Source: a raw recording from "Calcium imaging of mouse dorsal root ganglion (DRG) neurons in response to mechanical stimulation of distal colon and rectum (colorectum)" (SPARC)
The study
The authors image whole thoracolumbar and lumbosacral DRGs, still connected to the colorectum ex vivo, to record sensory neuron responses to mechanical stimuli (distension, mucosal shear) and then to chemical stimuli, and to map where responding neurons lie.

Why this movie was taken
It is one of many routine recordings in the collection, not chosen for what it shows. It films the T13 DRG of a female mouse (15.7 weeks, saline group); the file name indicates mucosal shear, fluid flow along the colorectal lining. VGLUT2 sensory neurons express GCaMP6f (brighter when calcium rises); only a small share of a ganglion's neurons serve the colon. Top: widefield fluorescence, reduced in size. Bottom: the same field aligned, showing each spot's rise over baseline relative to its surroundings (black none, white 4%), lightly smoothed; it hides field-wide changes, and movement, focus shifts or debris can light it up. There are 175 frames, 0 to 34.8 s, about 0.2 s apart (one in 12 of 2100 kept), so brief events can be missed. Stimulus onset and scale are not recorded; the record's frame rate and pixel size do not fit this file.

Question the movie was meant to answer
Does calcium change in any neurons of this ganglion during the mucosal shear recording, and if so where and when?

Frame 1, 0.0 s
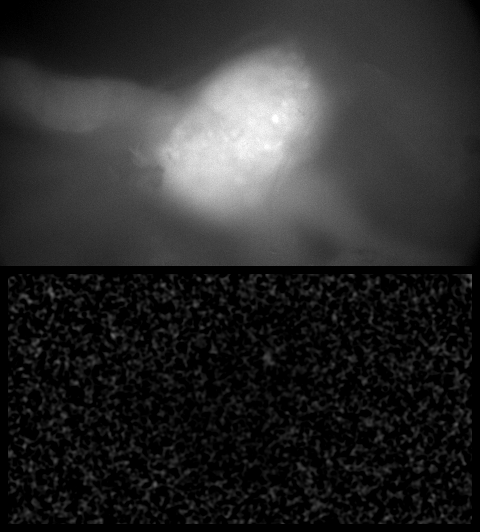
The T13 ganglion holds the cell bodies of sensory neurons whose single axon splits, one branch running out through the nerve toward body wall or viscera and the other through the dorsal root to the spinal cord. The bright oval is this packed mass of VGLUT2 neurons expressing GCaMP6f, and the paler bands leaving both ends are probably nerve and root. When fluid shears the colorectal lining, mechanically gated channels in colonic endings should depolarise them. Spikes then travel to the ganglion and can invade the soma, where voltage-gated calcium channels open and GCaMP6f brightens within a fraction of a second, decaying more slowly. Because few T13 neurons serve the colon, a response should be confined to one or a few cells.

At this moment the ganglion appears largely quiet. A few somata stand out against the diffuse glow, which includes light from deeper cells, but steady brightness could reflect strong reporter expression or high resting calcium rather than firing. The rise map shows mostly grain across tissue and background alike; one slightly brighter patch in the ganglion's upper part barely exceeds it and cannot yet be called a response. Whether shear has begun is unknown.

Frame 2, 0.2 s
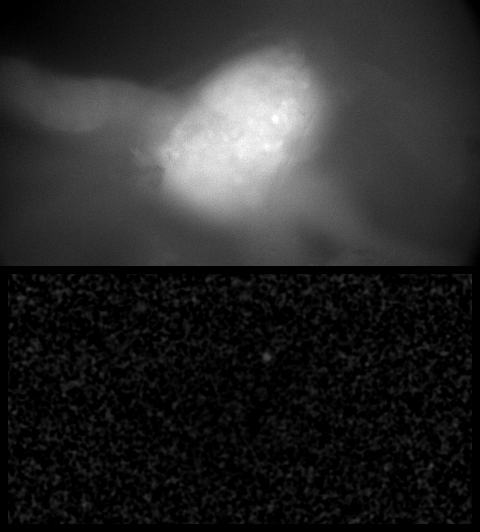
One neuron in the upper part of the ganglion may be holding slightly more calcium than its baseline. The faint patch I hesitated over at the start is still in the same place, and it now stands out as a compact, roughly soma-sized spot while the grain around it has changed and dimmed. Random noise rarely repeats in one place, so this makes a real local source more likely. The rise is only about 1 to 1.5%, though, and it does not sit on the brightest soma.

If it is a neuron, a few spikes could have let calcium in through voltage-gated channels, or it could be settling from earlier firing. In this kind of preparation a somatic GCaMP6f transient takes about 1 to 2 s to return to baseline (PMC6513768), so two frames cannot separate these. A small focus change is a weaker rival, because the outlines of the other somata are equally sharp in both frames. The other somata show no distinct rise, so there is no sign of a wider response, and any link to shear remains untested.

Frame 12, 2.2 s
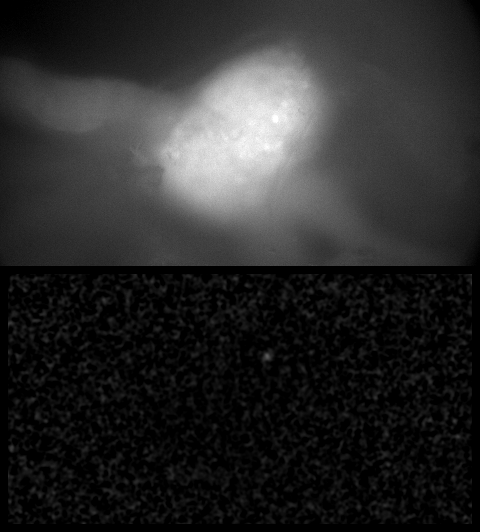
The same upper-ganglion neuron holds its calcium above baseline for the whole two seconds. The spot stays compact, soma-sized and fixed, averaging about 1.5% above its surroundings with perhaps a slight swell around 1.4 to 2.0 s, while the grain around it reshuffles. That persistence makes random noise very unlikely.

It also weakens my idea of a few spikes just before the recording, since a GCaMP6f transient from a short burst should have visibly faded by now. Slow clearance after heavier earlier activity is weakened too, because the signal does not decline overall. More likely explanations are low-rate ongoing firing that keeps topping up somatic calcium, which in this type of preparation raises the GCaMP6f baseline once spikes come faster than about one every two seconds (PMC6513768), or a baseline taken when this cell was dimmer. A focus offset is a weak alternative, because it should also alter the sharper somata, and they stay steady.

No other soma shows a sustained rise, so the rest of the visible ganglion stays quiet. Without an onset in view, nothing yet ties this cell to mucosal shear.

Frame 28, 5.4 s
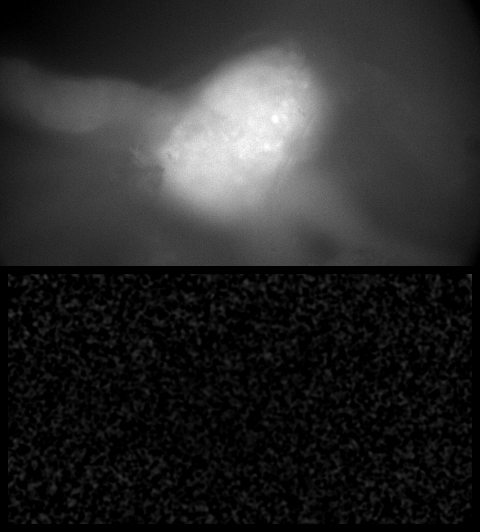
The upper-ganglion neuron has let most of its extra somatic calcium go after one further rise. Its signal climbed to about 2.2% by 3.6 to 3.8 s, roughly halved by 4.2 to 4.4 s and had sunk into the grain on the map by 5.4 s. The soma itself still seems to hold about half a percent. A modest climb followed by a loss lasting about a second and a half fits a cell that was firing at a low rate, fired a few extra spikes, then fired more sparsely. Pumps and exchangers would clear the calcium while GCaMP6f dims, and the pace matches the 1 to 2 s return measured for DRG somata in this type of preparation (PMC6513768).

This weakens my earlier suggestions of slow clearance alone, which should only have declined, and of a fixed baseline offset, which should have stayed. A passing focus shift is also unlikely, since the other somata keep their sharpness and brightness while this one signal rises and falls.

No other neuron lights up. The cell was already active at the first frame, so this could be spontaneous firing or the tail of a shear response.

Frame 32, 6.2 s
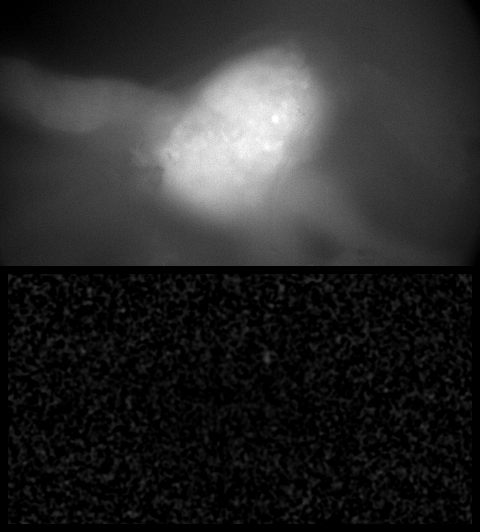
The upper-ganglion neuron is probably starting to gain calcium again. A compact spot is just distinguishable at 5.8 to 6.0 s and clearer at 6.2 s, exactly where the earlier signal faded, as the rise recovers from about half a percent to about 1%. A few new spikes have probably reopened its voltage-gated calcium channels. The earlier fall would then be a slackening in low-rate, irregular firing that did not let the soma empty fully.

Focus explains this poorly: the somata are no sharper at 6.2 s than at 5.4 s, and the brightest soma does not change. The tissue makes one tiny sideways jog near 5.6 s, only a few percent of a soma's width, but that comes after this neuron's decline and before its recovery, so it does not account for either.

No other neuron shows a distinct, lasting rise, so there is still no group response and nothing that can be linked to shear.

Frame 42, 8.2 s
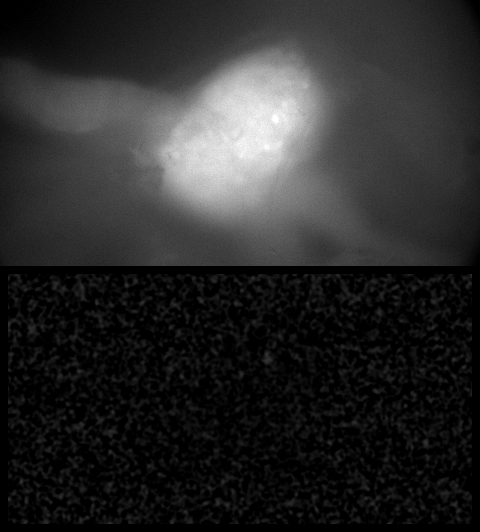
The upper-ganglion neuron has gone through a second small calcium rise and is now letting it go. The signal strengthened by 6.6 s, held at about 1.4% from 6.8 to 7.8 s and had fallen to about half a percent by 8.2 s. Its return to the same place supports my tentative call of renewed activity, and this rise is smaller than the first peak. A low-rate or irregular burst could hold somatic calcium up for a second or more, and when spikes thin out, extrusion and uptake into stores would bring it down.

The spot's outline also changed, from broader and lopsided at 6.6 to 6.8 s to compact by 7.4 s. A soma filling with calcium should brighten without changing outline, so noise on so faint a signal, or light scattered through overlying cells, probably contributes. Its centre stays put and the ganglion's other somata keep their sharpness, so a repeated focus shift is unlikely.

No other neuron joins it, so recruitment by shear is still not shown.

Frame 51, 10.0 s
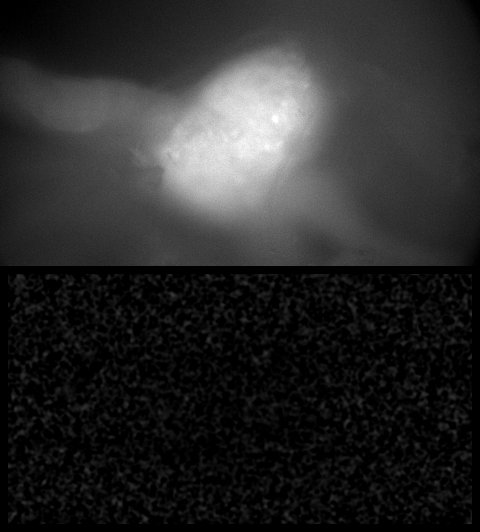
The upper-ganglion neuron finishes its second decline in two steps. After the dip at 8.2 s its signal steadies or slightly recovers, to about 1% from 8.4 to 8.8 s, then drops over roughly half a second and lies within about 0.3% of baseline from 9.4 s. A few late spikes would explain the short shoulder, and the final loss is what GCaMP6f should show once spikes stop or become sparse and the soma pumps calcium out. The ganglion does soften very slightly in a single frame at 8.8 s, yet this neuron's signal does not dip with it, which argues against focus as the source.

Silence on the map does not prove electrical silence: isolated spikes may admit too little calcium to see, especially in a cell blurred by overlying tissue.

No other neuron shows a lasting local rise. For about the last half second the ganglion is therefore at its quietest so far. If shear is already under way, it is not driving detectable, sustained firing in any neuron in view.

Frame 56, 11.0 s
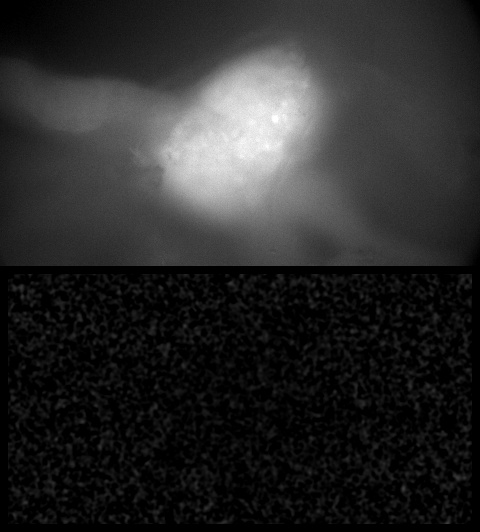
The ganglion stays quiet: no neuron, including the upper-ganglion candidate, shows a clear local calcium rise from 10.0 to 11.0 s, and the rise map holds only grain that reshuffles between frames and is no stronger over the ganglion than outside it. The candidate's signal has now been at or near baseline for more than one and a half seconds, longer and deeper than its dip around 5.4 s, when it kept about half a percent. Its firing has probably stopped or become too sparse for calcium to build up in the soma.

The ganglion's sharpness and position are the same now as while the candidate was bright, so its disappearance is better explained by falling calcium than by a loss of focus.

The brightest somata keep their steady glow without a local rise, which fits strong reporter expression or stable resting calcium better than changing activity. No shear response is detectable here.

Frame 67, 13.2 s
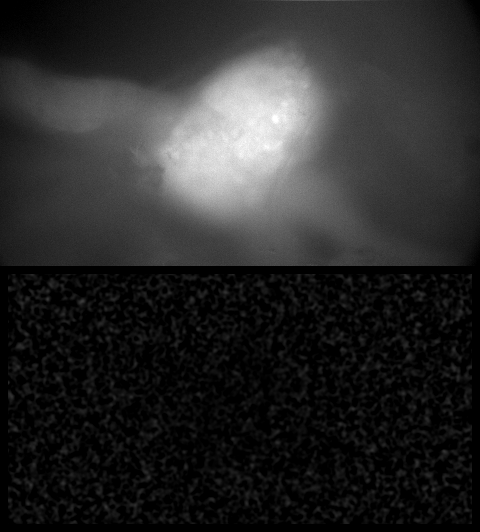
The ganglion stays quiet from 11.0 to 13.2 s. No soma gains calcium locally, and the rise map is again only reshuffling grain, weaker over the ganglion than over the dim surroundings. The upper-ganglion candidate has now been silent for nearly four seconds, well beyond its earlier dip of about a second, which never quite reached baseline. Its low-rate firing has probably ended for now rather than merely paused, since even a modest train should have rebuilt visible calcium in that time. A brief speck at 12.4 s lies outside the ganglion at the field's edge and lasts one frame, so it is not neuronal.

The somata keep the same sharpness throughout, so this quiet is not a matter of the cells slipping out of focus. Any shear under way is producing no detectable somatic response here, although activity in deep cells or isolated spikes could escape detection.

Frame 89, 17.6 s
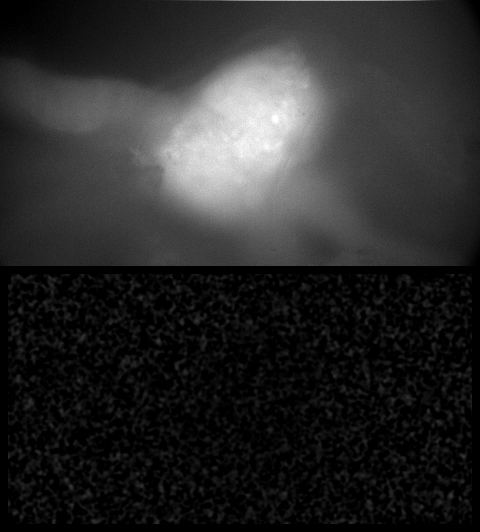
The ganglion stays quiet from 13.2 to 17.6 s: no soma gains calcium locally, and the rise map shows only reshuffling grain that is no stronger over the neurons than over the surrounding tissue. The upper-ganglion candidate has now been at baseline for about eight seconds, roughly as long as the whole early period in which it came and went. Its activity was probably a limited bout rather than steady pacemaker-like firing. Tissue still settling in focus early on is a poor alternative, since the ganglion's sharpness is no different now from then.

The brightest somata keep their glow and position, again pointing to stable expression or resting calcium. If fluid is shearing the mucosa by now, it is evoking no sustained somatic calcium rise in view. That would not be surprising: mucosal afferents make up only about 4% of the mechanosensitive colonic fibres in the mouse splanchnic nerves, which carry the thoracolumbar supply, and are far commoner in the pelvic nerves (PMC6288476). A very brief, weak transient could still be missed.

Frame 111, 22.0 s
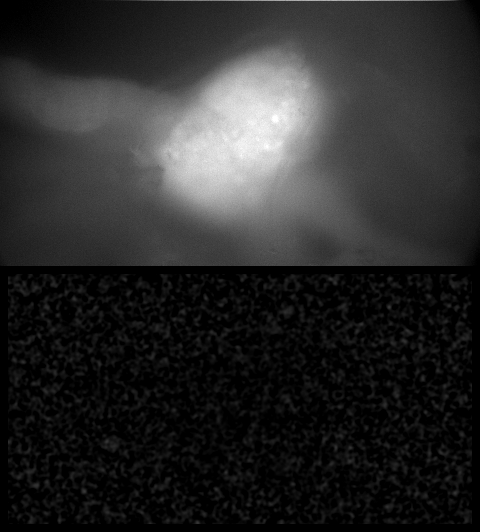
The ganglion stays quiet from 17.6 to 22.0 s. No soma builds up calcium locally, and the rise map over the neurons remains weak, reshuffling grain. The upper-ganglion candidate has now shown no detectable return for more than twelve seconds, so if it is a neuron, its early activity looks still more like an isolated bout than a recurring rhythm.

A faint, broad patch appears at 22.0 s, but it lies in the dim tissue beside the ganglion, outside the packed cell bodies, and is not evident at 21.2 s. It is therefore probably noise, drifting debris or a slight tissue shift rather than a sensory neuron firing.

The brightest somata keep their steady glow. If shear is under way, either few colonic afferents have somata near this surface, or their spikes are too sparse to raise somatic calcium visibly. The silence cannot separate these, nor exclude that flow has yet to begin.

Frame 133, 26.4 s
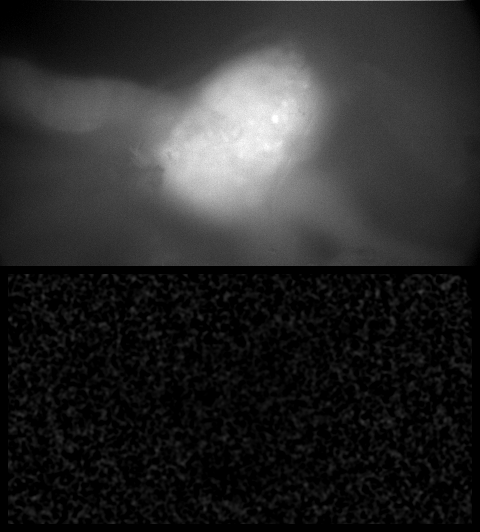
The ganglion stays quiet from 22.0 to 26.4 s: no soma gains calcium locally, and the rise map over the packed neurons holds only weak, reshuffling grain. The faint patch in the tissue beside the ganglion is gone by 22.8 s and does not return, which supports reading it as noise or passing debris rather than a cell.

The upper-ganglion candidate has now been at baseline for about seventeen seconds, so its early signal remains an isolated episode, most simply one irregular bout of firing. The somata are no sharper at 26.4 s than at 22.0 s and hardly move, so nothing in the tissue's position hides or mimics a response here.

If shear is under way, any colonic neurons in view are probably unresponsive or firing too sparsely to raise somatic calcium detectably. A change shared by the whole ganglion would not show on the rise map, but the ganglion's own glow is also steady to within about half a percent.

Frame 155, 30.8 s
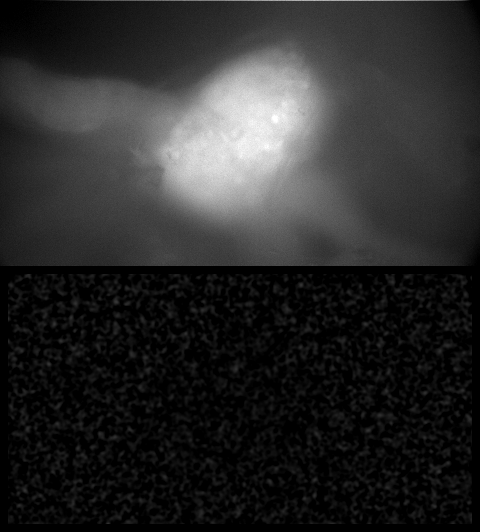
The ganglion stays essentially quiet from 26.4 to 30.8 s: no soma shows a clear build-up of calcium, and the rise map over the packed neurons remains weak, reshuffling grain. At 30.8 s a small, faint patch lies over the ganglion's upper part, but about four soma widths from the early candidate, so it is not that cell returning. It seems to gather gradually over the preceding second yet reaches only about half a percent, no more than chance fluctuations reach elsewhere in the ganglion, so I do not count it as firing. A real calcium rise should persist and fade smoothly as GCaMP6f decays, so the next frames can test it.

The somata are about as sharp as at 26.4 s and the brightest ones keep their steady glow. If shear is under way, it has still recruited no neuron detectably, and the early candidate has been at baseline for about twenty-one seconds.

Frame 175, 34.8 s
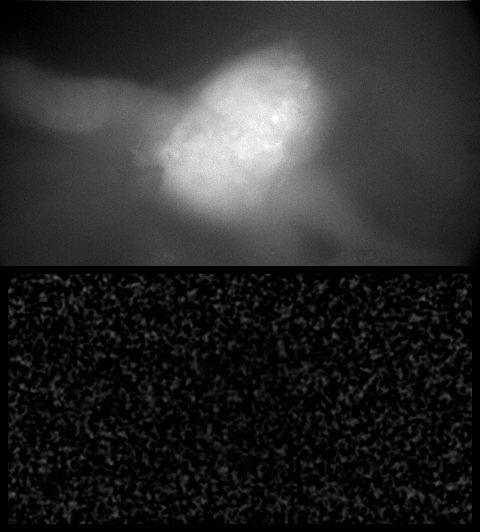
The ganglion ends the recording quiet: from 30.8 to 34.8 s no soma builds up calcium over successive frames. The faint upper-ganglion patch at 30.8 s is gone by 31.4 s, too weak and brief to support firing. At 34.8 s the grain strengthens abruptly, but it does so across the tissue outside the ganglion as well and without soma-shaped spots, so it is probably noise or an end-of-movie processing effect rather than neurons firing together. A weak streak near the ganglion's upper edge in that last frame cannot be tested further.

Over the whole movie, then, one upper-ganglion neuron-like spot held about 1.5% extra signal, peaked near 2.2% at 3.6 to 3.8 s, fell to about half a percent around 5.4 s, rose again to about 1.4% and lost that by about 9.4 s, then stayed at baseline for some twenty-five seconds. A low-rate, irregular bout of firing explains this best, since nothing else in the ganglion changed in brightness or sharpness with it. No neuron shows a clear shear response, and the ganglion's overall glow changed by less than 1%, though sparse spiking and deep cells could be missed.

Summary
The T13 ganglion packs the cell bodies of sensory neurons whose axons link the periphery to the spinal cord. When a colonic ending is sheared, mechanically gated channels should depolarise it. Spikes can then invade the soma and open voltage-gated calcium channels, so GCaMP6f brightens quickly and dims more slowly as calcium is cleared.

Here one neuron was probably active early and the rest of the visible ganglion was quiet. A compact, soma-sized spot in the upper part sat about 1.5% above baseline from the start, peaked near 2.2% at 3.6 to 3.8 s and fell to about half a percent by 5.2 to 6.0 s. It rose again to about 1.4% at 6.8 to 7.8 s, lingered near 1% at 8.4 to 8.8 s and reached baseline by about 9.4 s. Falls lasting one to two seconds fit GCaMP6f in DRG somata (PMC6513768), so a neuron firing at a low, irregular rate is the best reading. Focus is a poor one: the other somata kept their sharpness and brightness while this spot came and went. From then to 34.8 s no soma clearly built up calcium. The stronger grain at 34.8 s extends outside the ganglion and resembles that at 0.0 s, so it is probably an effect of processing at the movie's ends.

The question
Yes, probably in one neuron, in the ganglion's upper part, from before the first frame to about 9 s; no other neuron changed detectably. Its signal is several times the noise and is seen in the fluorescence itself as well as on the rise map. Whether shear caused it cannot be told, because stimulus onset is unknown and the neuron was already active at 0.0 s. The same spot also shows small rises in another shear recording and in a probable distension recording of this ganglion, so it is not specific to this shear run and may be ongoing activity. The later silence cannot be called insensitivity. The ganglion's overall glow changed by less than 1%, broadly with the background, so there was no large shared calcium rise. Rises below about 1% in a single soma, deep cells and events between kept frames could be missed.

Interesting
1. The neuron's calcium rose in two early episodes, then stayed at baseline for about 25 s. This could be spontaneous firing or a shear response that adapted. Mouse mucosal afferents are usually silent at rest and answer light stroking with a brief burst (PMC6288476), which fits a cell already active at the first frame poorly unless flow had already begun. I am fairly confident that it is a real local signal, but not of its trigger or that it serves the colon. Tracing that soma in all 2100 frames, with repeated timed shear, no-flow controls and sodium-channel block, would test it.

2. The active neuron is not the brightest soma, which kept its glow without a local rise. Brightness therefore probably reflects reporter level or resting calcium rather than changing activity. I am fairly confident that it was steady, but not of the cause. A calcium-independent marker or ratiometric dye, plus a depolarising stimulus, would separate these.

3. The rise is smaller than expected. In similar lumbosacral recordings a single spike usually lifts GCaMP6f by more than 3% (PMC6513768), yet this neuron never exceeded about 2.3%. Light from the glowing cells around it, or a soma lying below the focal plane, probably dilutes its signal. This is a guess. Optical sectioning, or single spikes evoked through the dorsal root while imaging this plane, would show what one spike looks like here.

